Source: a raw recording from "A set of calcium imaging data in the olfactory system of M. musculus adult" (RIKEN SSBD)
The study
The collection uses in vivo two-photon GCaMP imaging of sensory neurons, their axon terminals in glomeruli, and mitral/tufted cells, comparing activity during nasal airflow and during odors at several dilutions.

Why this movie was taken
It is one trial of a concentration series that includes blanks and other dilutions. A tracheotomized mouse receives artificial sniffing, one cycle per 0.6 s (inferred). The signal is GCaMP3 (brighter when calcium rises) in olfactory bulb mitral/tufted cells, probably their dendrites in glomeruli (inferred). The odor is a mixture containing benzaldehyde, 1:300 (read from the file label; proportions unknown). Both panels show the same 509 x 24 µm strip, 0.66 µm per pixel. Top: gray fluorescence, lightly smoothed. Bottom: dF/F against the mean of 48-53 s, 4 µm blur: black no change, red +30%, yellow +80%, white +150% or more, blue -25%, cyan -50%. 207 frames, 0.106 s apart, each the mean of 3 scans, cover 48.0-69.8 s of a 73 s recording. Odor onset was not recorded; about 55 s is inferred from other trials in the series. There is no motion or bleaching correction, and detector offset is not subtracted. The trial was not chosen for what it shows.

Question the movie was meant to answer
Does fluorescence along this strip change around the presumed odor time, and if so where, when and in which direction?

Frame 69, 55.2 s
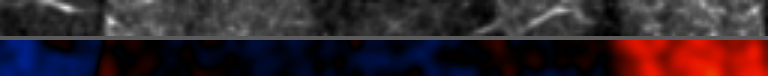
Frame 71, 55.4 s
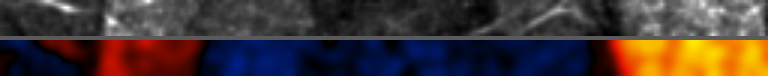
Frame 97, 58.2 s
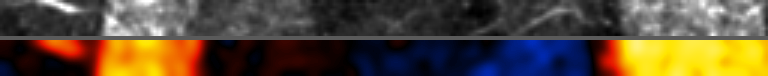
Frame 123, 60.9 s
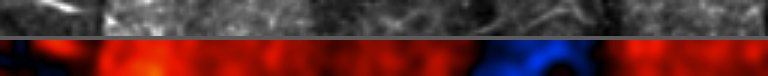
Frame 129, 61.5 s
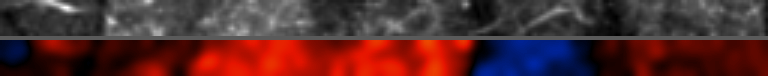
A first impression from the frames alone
The two excitation phases of one tuft have different internal maps as well as different sniff phases. Seen: in the first phase (55.2-61 s) signal fills the whole patch, is highest close to the gap (58.2, 59.7 s), and a weaker rise extends into the gap, where small specks become visible. In the second phase a narrow streak, roughly 10 µm deeper into the patch, rises first (62.9 s, while the far part is near baseline) and stays highest to 69.8 s; the rise in the gap is reduced. The notes treat the patch as one unit and report only the half-sniff shift. Inference: different dendrites may carry the two phases, for example tufted cells first and mitral cells later. In other work these two classes fire at different sniff phases, which could explain map change and phase shift together. Two adjoining glomeruli, or juxtaglomerular cells in the gap, are alternatives.

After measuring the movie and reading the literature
One streak gains weight in the second response
In 3 of 3 odor trials from one patch of mouse olfactory-bulb dendrites, the second rise was weighted more toward a narrow strip than the first, but the whole patch, strip included, shifted its sniff rhythm together, so spatially separate dendrites taking turns do not explain the timing shift.

What could not be tested comes first. There is no cell label, structural channel, odor trace or sniff trace, so cell class and axial focus cannot be checked directly, and everything here is one tuft in what appears to be one mouse.

A patch of mitral/tufted dendrites brightens twice, from about 55 s and again from about 63 s. In 3 of 3 benzaldehyde-mixture trials the second rise is weighted more toward a narrow streak: its absolute change relative to the far part goes from 1.09 to 1.39 at 1:300, 1.01 to 1.81 at 1:100 and 1.15 to 1.57 at 1:900. A blind sliding window puts the largest gain at the same place in all three. Matched brightness keeps the gain, though part is already present while the first rise decays.

Other parts of the observation fail. The early peak beside the gap comes from dividing by a dim baseline. The gap's share falls only at 1:100. The streak clearly leads only here.

The proposal was that different dendrites, perhaps tufted then mitral cells, explain map and phase together. Spatially distinct carriers with different sniff phases should give different jumps. Instead at least 99.5% of 3540 tuft pixels in each of 3 trials jump within 30 degrees of the patch mean, and sniff-amplitude maps correlate at 0.85-0.93. The streak differs by 4-5 degrees. Intermingled classes are not excluded, and smoothing favors uniformity. The neighboring bent dendrite shifts 25-70 degrees between the same windows, so the absolute jump is less certain than its uniformity.

Drift counts against a clean biological reading. The blank shows a reproducible slow change, correlated 0.24-0.50 with the residual maps, and valeraldehyde shows a small step of its own. Removing the blank's change, sideways shift and blur leaves about two thirds to three quarters of the streak excess in 3 of 3 trials. The ratio also falls in the 1:100 trough and steps up with the second rise, unlike steady drift.

The best account, inferred, is a tuft that shifts timing nearly as a unit while its processes differ in gain or adaptation as the odor wanes. The nearest paper I opened, PMC6597857, already shows diversity among sister tufted cells under artificial inhalation; what is left as new is a repeatable within-tuft reweighting between two rises. The probable source paper was not readable, so it may be there.

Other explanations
1. Tufted cells first, mitral later (first reader). Needs a cell label (not available) and predicts phase jumps that differ with the map. Against: near-uniform jump in 3 of 3 trials; published inhalation dynamics of the classes largely overlap. For: a review states different respiratory phases; the streak's 4-5 deg smaller jump is in the same direction 3 of 3, though tiny. Finely intermingled classes remain possible. About 0.1.
2. Focus drift or slow change. For: blank creep map is reproducible and correlates 0.24-0.50 with the residual; bent-dendrite contrast rises 0.22 to 0.26 in the main movie. Against: about 65-77% of the streak excess survives the nuisance regression; streak/far falls to 0.92 in the 1:100 trough and steps up with the second rise. The blank is a limited model of axial drift. About 0.2 as the main cause; probable contributor.
3. Two adjoining or mixed glomeruli (4.8% in normal mice). Against: shared phase jump, patchy rather than two-block residual. About 0.1.
4. Lost airflow-driven baseline. Regression on baseline and trough referencing leave the gain. About 0.05.
5. Juxtaglomerular cells in the gap: gap share unchanged in 2 of 3, reduced at 1:100. About 0.03.

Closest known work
Nearest: PMC6597857 (opened at passages): artificial inhalation, two-photon; sister tufted cells of one glomerulus differ in timing; mitral and superficial tufted dynamics overlap. Same: diversity inside a glomerulus. Differs: 0.25 Hz inhalations, no map comparison between two response phases. Left as new: a repeatable within-tuft reweighting between two rises with a nearly shared phase jump, in one tuft.
PMC5890244 (opened at passages): sister cells of the M72 glomerulus respond diversely; not explained by preferred sniff phase. Differs: spiking, awake.
PMC6265328 (opened at passages): glomerular microdomains. Differs: sensory axons, separated by odor.
PMC13066794 (opened at passages): ON and OFF responses in mitral/tufted dendrites, between glomeruli.
PMC8059884 (opened at passages): glutamate drive matches tuft calcium; passages read treat whole glomeruli.
PMC10957668 (opened at passages): review; mitral and tufted cells at different respiratory phases.
PMC11908152 (opened at passages): non-monotonic concentration responses of glomeruli.
PMC3578271 (abstract only): juxtaglomerular cells coding offset.

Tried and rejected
Near-gap peak: dF/F of a dim baseline. Separate sniff phase for the streak: only 4-5 deg from the patch mean. Saturation: at most 0.04% of tuft pixels. Pure amplitude compression: matched comparison keeps a gain in 3 of 3, smaller at 1:900. Sideways shift or blur: residual correlations within 0.15 of zero. Early 1:100 phase-2 ratio 6.31: discarded, near-zero denominator. 1:900 trough referencing is weak because signal stayed 1.4-1.8 times baseline.
Correction to my first version: I said the bent dendrite barely changes phase. That holds across the switch here (59 to 50 deg), but between the longer windows it shifts -42, -70 and -25 deg, so it is not a clean clock and the absolute size of the tuft jump, above all at 1:100, is uncertain. Uniformity across the tuft does not depend on it.
Raw data handling: 3-scan averaging (0.106 s) attenuates fast signals equally across the patch; it cannot create a streak, but offsets of a few degrees are not interpretable. The 4 µm blur affects only the color panel; my phase maps used a 2 px blur and the display was lightly smoothed, which mixes close neighbors and favors uniformity. The excerpt stops at 69.8 s, so the 1:100 second rise is cut short. Detector offset cancels in dF.

